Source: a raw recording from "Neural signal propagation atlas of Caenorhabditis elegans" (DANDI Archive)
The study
The authors activate single head neurons with a cell-sized two-photon spot while imaging calcium across the head, to map how activity propagates between neurons and compare this with the anatomical wiring.

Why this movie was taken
It is one excerpt of many recordings, not chosen for what it shows, and may be uneventful. Worm 46 is an immobilized, awake young adult, wild-type background (AML462), with nuclear GCaMP6s (brighter when calcium rises) and the light-activated actuator GUR-3/PRDX-2 in its neurons. Left: fluorescence; small spots are neuronal nuclei, much larger blobs probably not neurons. Right: dF/F against the first 7 s, orange up, blue down, saturating at ±100%, each frame averaged with the one before; movement gives paired orange and blue edges. Pulses are aimed at RMDDL (7.6-8.1 s) and URXL (38.4-38.9 s). A ring marks the aim from 3 s before each pulse, red during it. A flash only during a pulse can be laser artefact. Each frame is a maximum projection of about 25 planes, so depth is lost; 2 volumes/s, 0-58.99 s. No motion or bleaching correction; scale not recorded; view may be rotated or mirrored.

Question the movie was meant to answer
Does fluorescence change in the targeted neurons or elsewhere in the head around each pulse, and if so where, when and in which direction?

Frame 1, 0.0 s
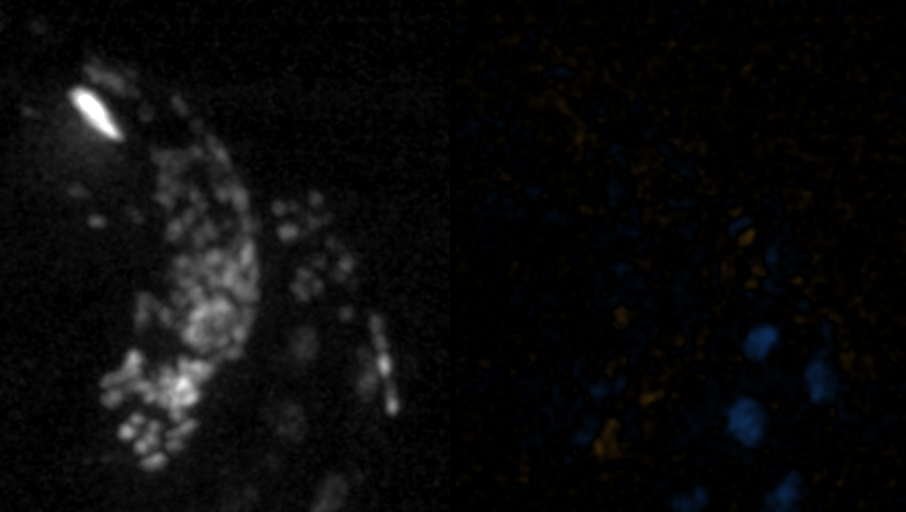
The head ganglia of this worm hold most of its neurons, packed around the nerve ring where their processes meet. The crowded small nuclei are those cell bodies, and the separate groups and the short chain beside them are probably other ganglia or nerve cord neurons. The neurons signal largely through graded voltage changes, chemical synapses, gap junctions and neuropeptides. Depolarization opens calcium channels, and calcium reaching the nucleus brightens GCaMP6s, a report that lags and smooths the electrical event. GUR-3/PRDX-2 lets a two-photon pulse excite one chosen neuron: first RMDDL, a head motor neuron, then URXL, an oxygen sensor. Any later change in other cells would suggest propagation, though spontaneous activity can coincide.

No pulse has yet been given, and the network is close to its baseline. Most nuclei show only faint, scattered deviations in dF/F, so no broad calcium event is under way. Several large, diffuse, probably non-neuronal bodies are below their own 7 s average, so they should brighten within that window, through calcium, movement or drifting focus. One small nucleus shows paired rise and fall edges, better explained by slight displacement than by calcium. Raw brightness, as in the saturated elongated body, does not by itself indicate activity.

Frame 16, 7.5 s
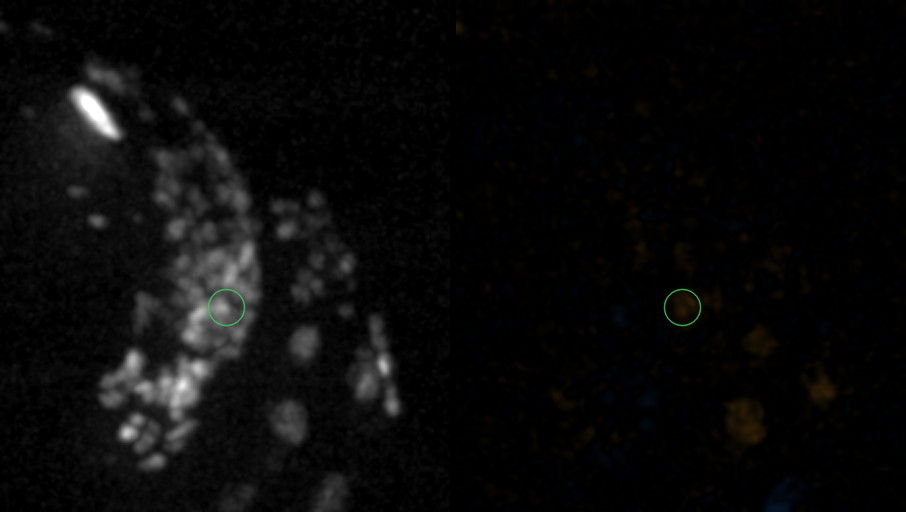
RMDDL shows no sustained calcium rise yet, and the neuronal network around it stays near its resting level. The ring marks the aim and the recorded pulse starts at 7.6 s, but in the 7.0 s sweep the tissue inside the ring brightens by about half, then returns to baseline in the next sweep. A change this brief is too fast for nuclear GCaMP6s to rise and clear, so it is probably laser light, and the recorded pulse time may run slightly late. The very faint dF/F rise still in the ring is mostly that flash carried over by frame averaging, not a calcium response. No group of neurons shows a sustained rise, which leaves a fairly quiet background.

The large, probably non-neuronal bodies did brighten as predicted, but then dimmed and recovered again. Three changed largely together, falling below baseline around 5 s and ending above it, while another near the edge of the view was sometimes high when they were low. Calcium in these cells could vary this way, but small movements in depth, carrying them in and out of the imaged volume, are probably a better explanation. Their fluctuations before any pulse make them poor evidence for evoked signalling later.

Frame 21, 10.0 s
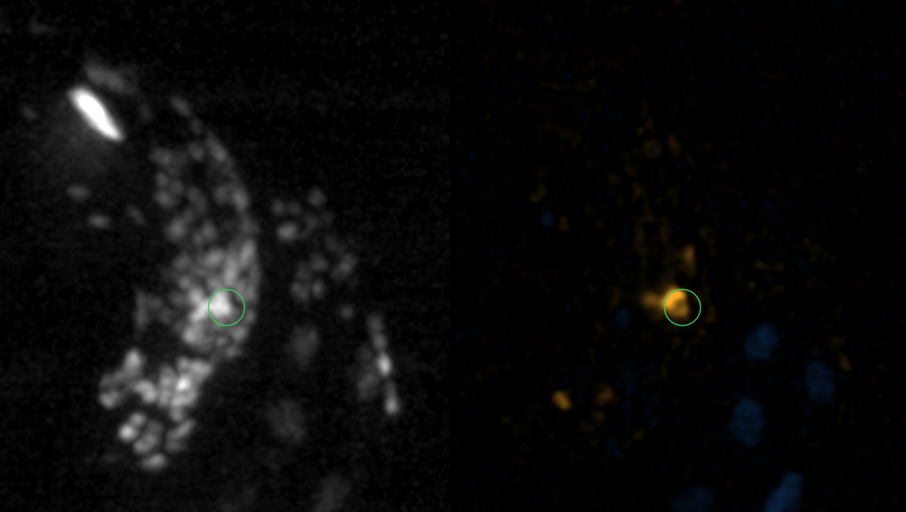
RMDDL, or a cell right beside it, is now in a strong calcium rise that began around the marked pulse and is still growing. The target is only slightly raised at 8.0 s, brighter at 8.5 s, about doubled in parts by 9.0 s and strongest at 10.0 s. The flash-like jump in the ring came earlier, at 7.0 s, and was gone in one sweep, whereas this rise keeps building, so it is not laser artefact. The lag fits GUR-3/PRDX-2, which is thought to sense light-generated peroxide (both are needed for peroxide responses in I2 neurons, PMC9521893) and depolarize the cell, followed by calcium entry and slow nuclear GCaMP6s; frame averaging delays it slightly further.

The rise is off-centre in the ring and extends into adjacent tissue, so a neighbour may be co-activated, driven synaptically, or overlapping in projection. A small nucleus nearby brightens from about 9.0-9.5 s, a candidate for propagation. Another, in the distant lower cluster, is less convincing because a crescent-shaped rise was already present there during the pulse. The large bodies dim together again, probably from movement in depth, so weak changes elsewhere remain ambiguous.

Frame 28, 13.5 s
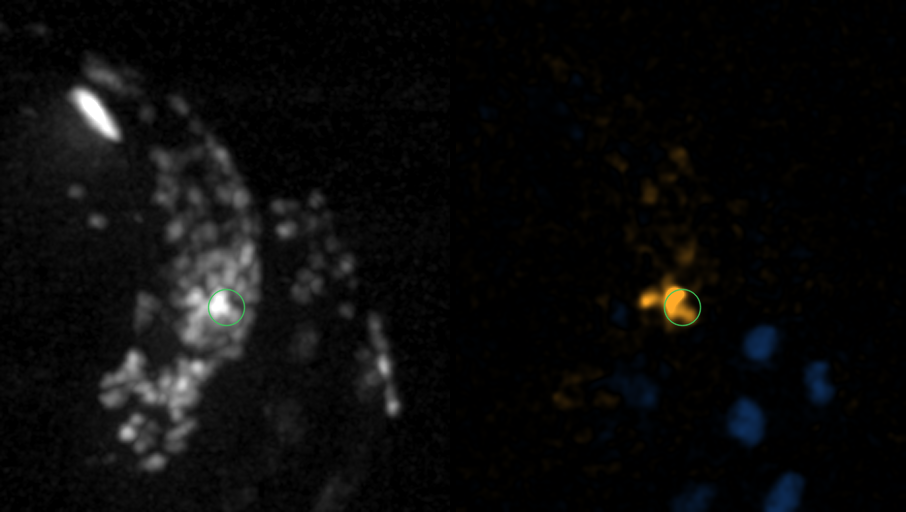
RMDDL, or the cell beside it, stays strongly elevated more than 5 s after the pulse, and its calcium signal is still growing rather than decaying. The rise reaches further into the ring by 13.5 s. Lingering peroxide signalling could prolong depolarization, and nuclear GCaMP6s decays slowly. RMD neurons can also hold plateau potentials in other work, so the cell may be sustaining its own activity.

The adjoining signal outside the ring sharpens into a separate spot that brightens steadily through 13.5 s, so a second neuron is probably recruited. Synaptic or electrical coupling could explain its slower rise, but weak direct excitation by the pulse remains possible.

The other nearby candidate weakens by 13 s, as do the spots in the distant cluster, suggesting brief activity or displacement. Faint patches scattered above the target are too weak to call propagation. The large bodies stay dim together, which still favours drift in depth.

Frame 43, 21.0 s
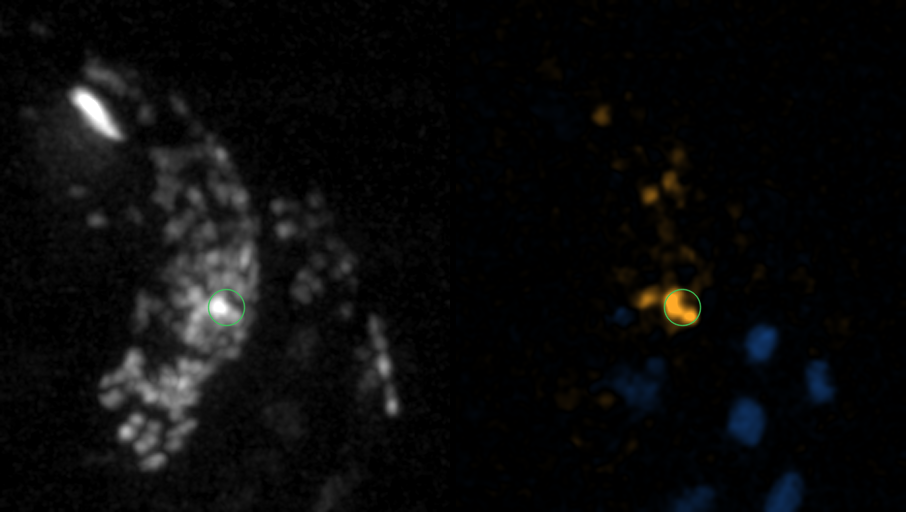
RMDDL, or the cell beside it, is still strongly elevated about 13 s after the pulse, but its calcium has probably passed its crest. The signal fills two lobes of the ring. In raw fluorescence the first lobe peaks near 14 s, at about three times baseline, and is down to about 2.5 times by 21.0 s, while the second climbs until about 18 s. They could be two overlapping neurons or parts of one nucleus that shifts slightly. dF/F saturates over both, which hides these opposite trends. Elevation this long still favours prolonged depolarization or a self-sustaining plateau over slow GCaMP6s decay alone.

The adjoining neuron peaks near 15 s and then fades, so its calcium follows its own course and is not simply glow from the target.

Farther along the ganglion, two small nuclei that were among the faint patches at 13.5 s have become distinct and persistent, and a third near the elongated body is clear from about 18.5-19 s. Slow synaptic or peptide signalling is possible, but a delay of many seconds also fits spontaneous activity or drift. A group of initially bright nuclei between RMDDL and the lower cluster sinks about a quarter below baseline. The large bodies hold steadily below baseline, as after a lasting depth shift.

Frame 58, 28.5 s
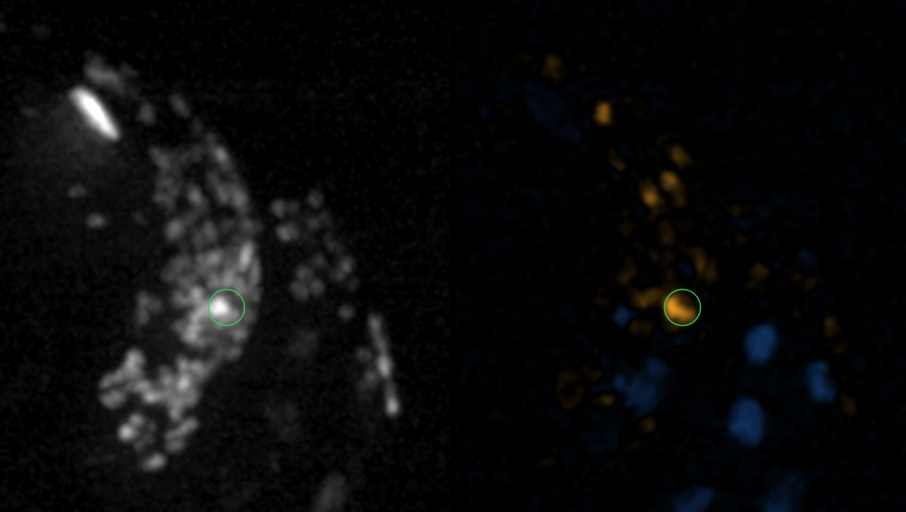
RMDDL, or the cell beside it, is well into its decline from the long calcium rise. The dF/F signal leaves saturation after about 23.5 s, but raw fluorescence in the first lobe had been falling gradually since about 15 s, and the second lobe follows; both are still well above baseline 20 s after the pulse. So slow a fall suggests that depolarization or calcium entry outlasted the pulse and is now waning, with pumps and buffers clearing calcium and slow GCaMP6s smoothing the descent. The adjoining neuron fades further, to roughly half above baseline.

The small nuclei farther along the ganglion and the one near the elongated body persist without following the target's decline. They could hold their own activity, but a lasting shift in position fits too, especially as several nuclei show crescent-shaped edges by 28.5 s.

A small nucleus beyond the adjoining neuron remains below baseline, and the bright group nearer the lower cluster slides to almost 30% below. Inhibition is possible, and displacement would look similar; uniform bleaching would not, because neighbouring clusters keep nearly their full brightness. Most large bodies stay dim; one at the edge of the view moves back toward baseline, more likely through motion than signalling.

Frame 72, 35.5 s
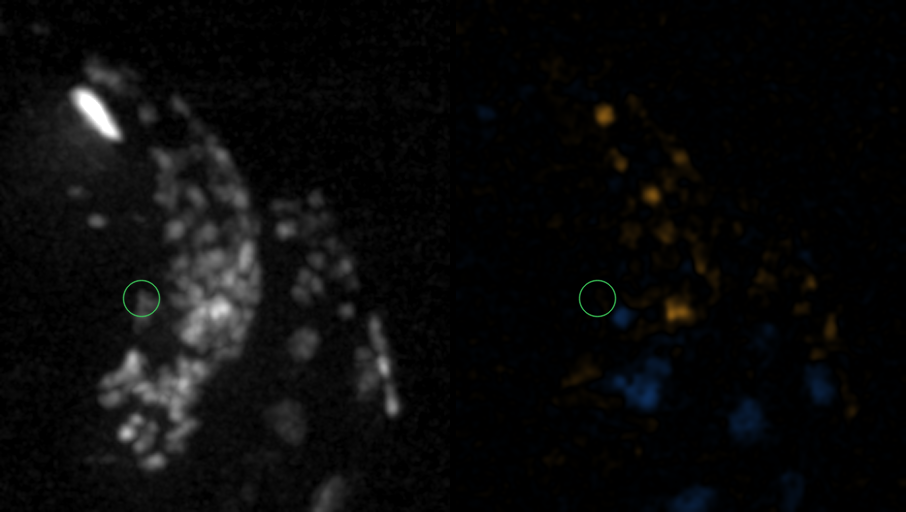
RMDDL, or the cell beside it, keeps unloading calcium: its signal falls gradually through 34.5 s and is weaker again by 35.5 s, yet remains above baseline some 27 s after the pulse. Pumping and buffering are probably overtaking a waning calcium influx, since slow GCaMP6s alone would hardly account for so long a tail. The final step may be partly motion, because two large bodies move back toward baseline together at 34.5-35.5 s, as in a return shift in depth. The adjoining neuron has faded almost into the background.

The nucleus near the elongated body and one of the pair farther along the ganglion stay elevated; its partner waxes and wanes, so displacement may contribute there.

URXL is now the aim but unstimulated, and the faint nucleus in the ring is close to baseline. The small nucleus just beside it was already below baseline, so continued dimness there should not be read as URXL-evoked inhibition.

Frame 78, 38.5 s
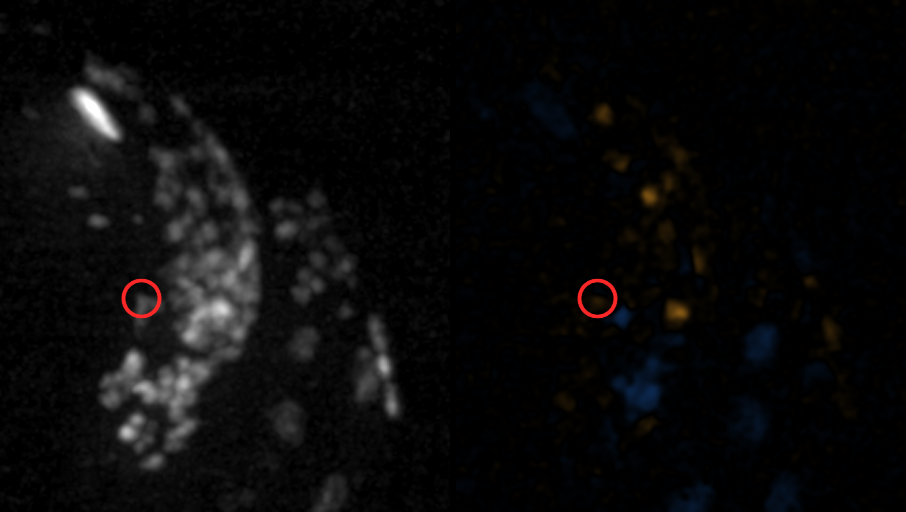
URXL is only now being stimulated, and it shows no convincing calcium response yet. Its nucleus brightens by about half in the single 38.0 s sweep and mostly drops back at 38.5 s, which leaves the very faint dF/F rise in the ring beside a slight dip. A blip that short, just before the marked frame, could be weak laser light, like the stronger one-sweep flash before RMDDL's marked pulse, or noise or small displacement; it is too brief for a nuclear calcium signal. A lag is expected, since RMDDL took about a second to rise clearly. URX normally depolarizes through oxygen-sensitive guanylate cyclases and cGMP-gated channels (PMC7170766); GUR-3/PRDX-2 should bypass that step.

RMDDL, or the cell beside it, has nearly stopped declining and keeps a compact residual signal 30 s after its pulse, so calcium has not returned to its starting level. This leftover activity, and the nuclei still raised farther along the ganglion, must not be credited to URXL. The nucleus near the elongated body is dimmer than at 35.5 s.

One large body rose to or above baseline at 36.5 s and then fell back, while another dimmed again, which again suggests movement in depth.

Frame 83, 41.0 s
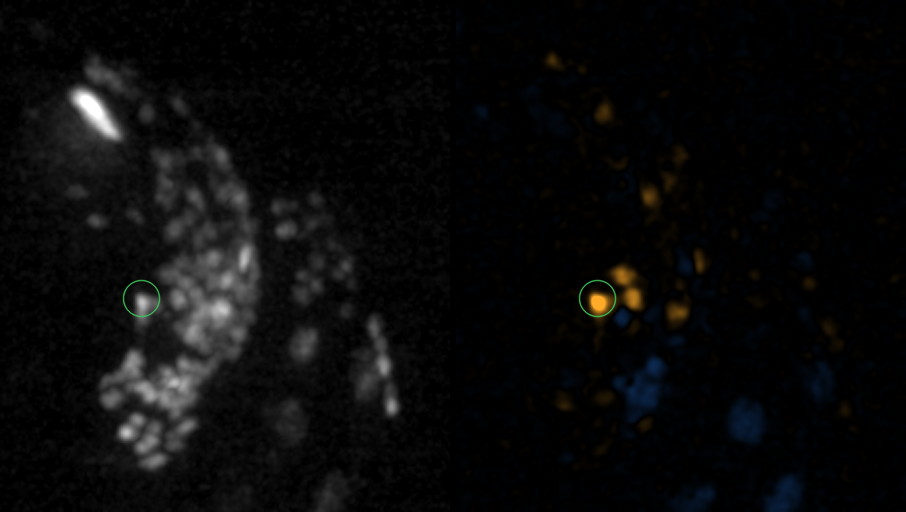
URXL now responds strongly to its pulse, and at least two nearby neurons rise after it. The targeted nucleus is only slightly raised at 39.0 s, clearly brighter at 39.5 s, and at the top of the dF/F scale in its core from 40.0 s; raw fluorescence is still climbing at 41.0 s, to more than three times baseline. Growth after the laser is off rules out a flash artefact and fits GUR-3/PRDX-2 depolarizing the cell, followed by calcium entry.

The two neighbours are faint at 39.5 s, distinct by 40.0 s and still rising at 41.0 s, more weakly than URXL. Synaptic or electrical coupling could recruit them, but weak direct excitation could also give this short lag. A small nucleus far from URXL, just beyond one end of the elongated body, also starts to brighten at 40.5-41.0 s; at that distance direct excitation is unlikely, so it is a candidate follower or a spontaneous event. The dim nucleus just beside URXL stays below baseline throughout, so not every close neighbour was excited, although its depth is unknown.

RMDDL's residual signal, or that of the cell beside it, does not rise with URXL. One large body regains baseline by 41.0 s while others stay low, so motion in depth may contribute to faint distant changes.

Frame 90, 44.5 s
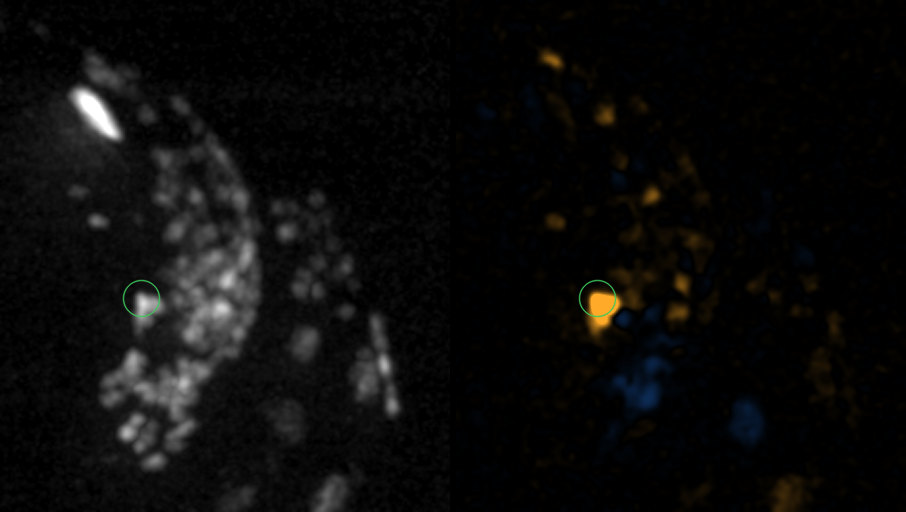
URXL stays strongly excited some 5 s after its pulse ended, so its calcium outlasts the laser as RMDDL's did, probably through lingering peroxide signalling or calcium entry sustained by depolarization. Its own nucleus crests near 42.5 s at about +350% and then levels off. The signal spreading out of the ring comes mainly from two adjoining nuclei, one away from the ganglion, rising gradually from about 42 s, and one toward it, rising steeply at 43.0-43.5 s. Both are probably separate neurons joining in, though overlap in projection blurs their borders.

The two early neighbours fade, dipping at 42.0-42.5 s, partly recovering at 43.5 s, then falling to about half above baseline by 44.5 s. They are therefore not glow from URXL.

The small nucleus beyond the end of the elongated body keeps climbing, to more than double baseline by 43-44.5 s. Beside RMDDL's slowly waning residual, another nucleus becomes distinct from about 42.5 s, and a separate isolated nucleus also brightens. All three are candidates for delayed recruitment. One large body swings from below to above baseline by 43.0 s, so a depth shift could mimic the weaker rises, but the nucleus beyond the elongated body brightens beside neighbours that stay constant.

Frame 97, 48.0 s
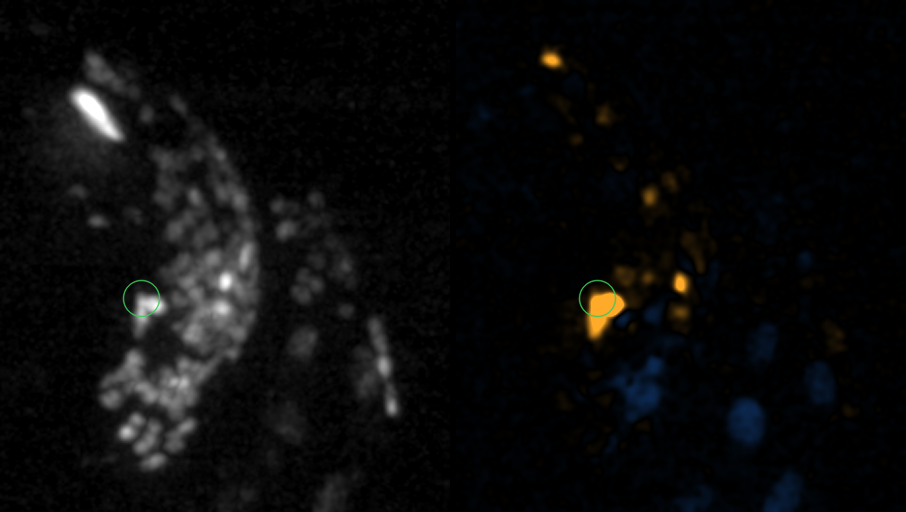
URXL holds a strong calcium elevation almost 10 s after its pulse, but its own nucleus no longer climbs, at about +300% against a crest near +350%. The two adjoining nuclei are still gaining: the one toward the ganglion rises steeply at 45.5-46.5 s and outshines URXL by 47.0 s, and the other reaches more than three times baseline. The saturated dF/F merges all three, so this later growth reflects neighbours joining in rather than URXL alone.

One of the two nuclei at the RMDDL site brightens markedly between 45.5 and 47.0 s, then stays high, while its partner hardly changes. This is probably the nucleus that emerged at about 43 s rather than RMDDL's residual. A steady neighbour argues against simple movement; delayed recruitment by URXL is possible, but so is spontaneous activity.

The nucleus just beyond the end of the elongated body surges over the same seconds, to about four times baseline by 47.0 s. Adjacent nuclei stay unchanged, and the same large bodies were equally low earlier without any such rise, so calcium explains it better than a depth shift. The nucleus on the ganglion side of the elongated body is a different cell and does not strengthen. The isolated nucleus fades in step with the large bodies, which weakens its case as a URXL follower.

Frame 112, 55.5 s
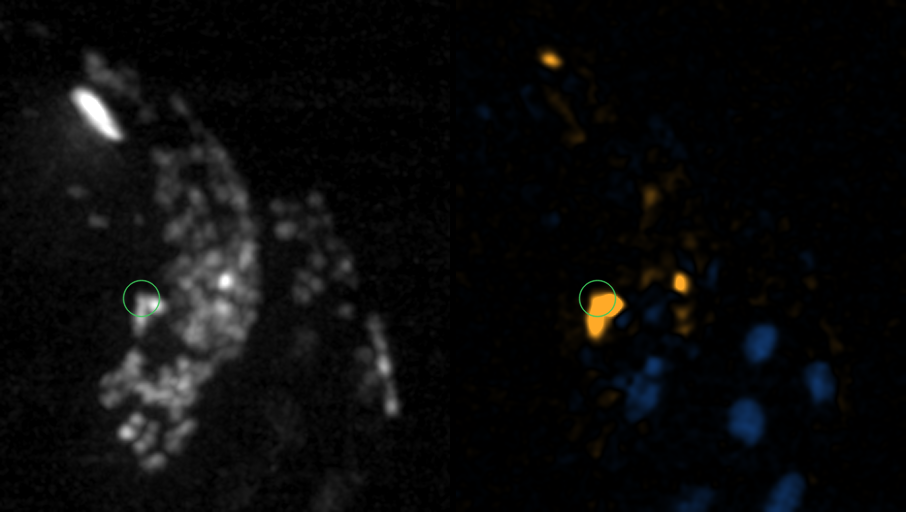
URXL keeps its calcium high some 16 s after its pulse, still saturating the dF/F scale, but raw fluorescence in its own nucleus has eased to about +250%, from a crest near +350%. The adjoining nucleus toward the ganglion stays above it at about +340%, and the one away from the ganglion levels off near +290%. The deepening notch between them by 55.5 s fits URXL slowly losing calcium while its neighbours persist. RMDDL's first lobe likewise began to fall within several seconds, so the display ceiling makes both responses look flatter than they are. URX sustains tonic calcium signals during oxygen stimulation in other work (PMC7170766), so its own channels may help, alongside lingering peroxide signalling.

The bright nucleus at the RMDDL site also stays high, a sustained state rather than a brief transient, while its weaker partner now resolves into two faint spots. The two early neighbours of URXL have returned to baseline by about 50 s. The nucleus beyond the end of the elongated body holds its rise until about 54 s and then begins to slip; the older raised nucleus on its ganglion side fades too. No new neuron clearly joins. Faint patches between URXL and the farther ganglion wane. One large body sinks further below baseline by about 52 s, so drift in depth may contribute to the weak losses.

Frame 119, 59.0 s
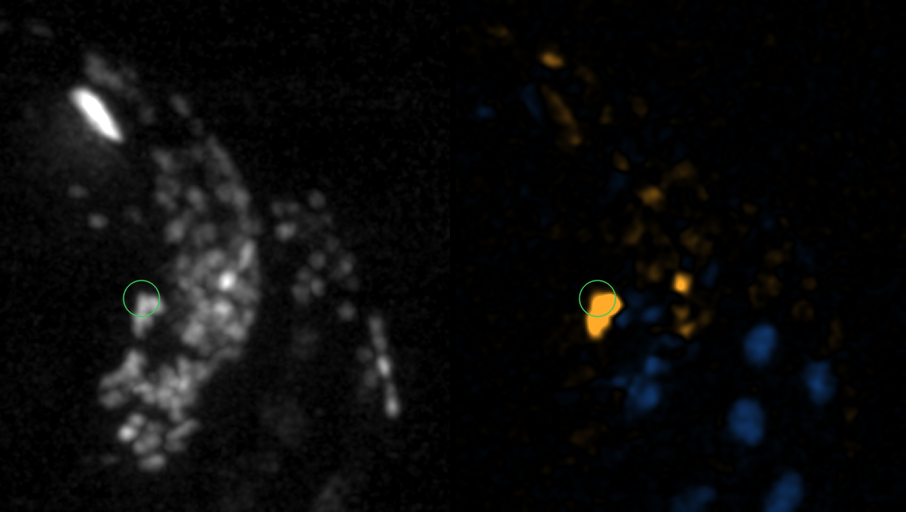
URXL remains strongly elevated about 20 s after its pulse, with raw fluorescence near +250%, clearly below its crest although dF/F still saturates over most of the area. The adjoining nucleus toward the ganglion, which had been brighter, drops from about +360% at 57.5 s to about +220% at 59.0 s, so the merged signal shortens on that side. Waning influx would fit, but a small displacement could contribute: faint rises appear together across the ganglion and the neighbouring cluster at 59.0 s, several with crescent edges.

The bright nucleus at the RMDDL site also dims a little at 59.0 s. The nucleus beyond the end of the elongated body has been losing signal for several seconds and is down to less than half its peak rise. A nucleus farther along the ganglion, already raised since RMDDL's response, strengthens modestly until about 58 s, then slips back while the large bodies hold steady, so its variation is not tied to theirs.

Overall, both targets, or cells right beside them, show delayed, long-lasting rises. The early neighbours after each pulse are the best short-latency candidates for propagation, though direct excitation could reach them. The late riser beyond the elongated body is too distant for that but may be spontaneous. All dips remain ambiguous after single pulses.

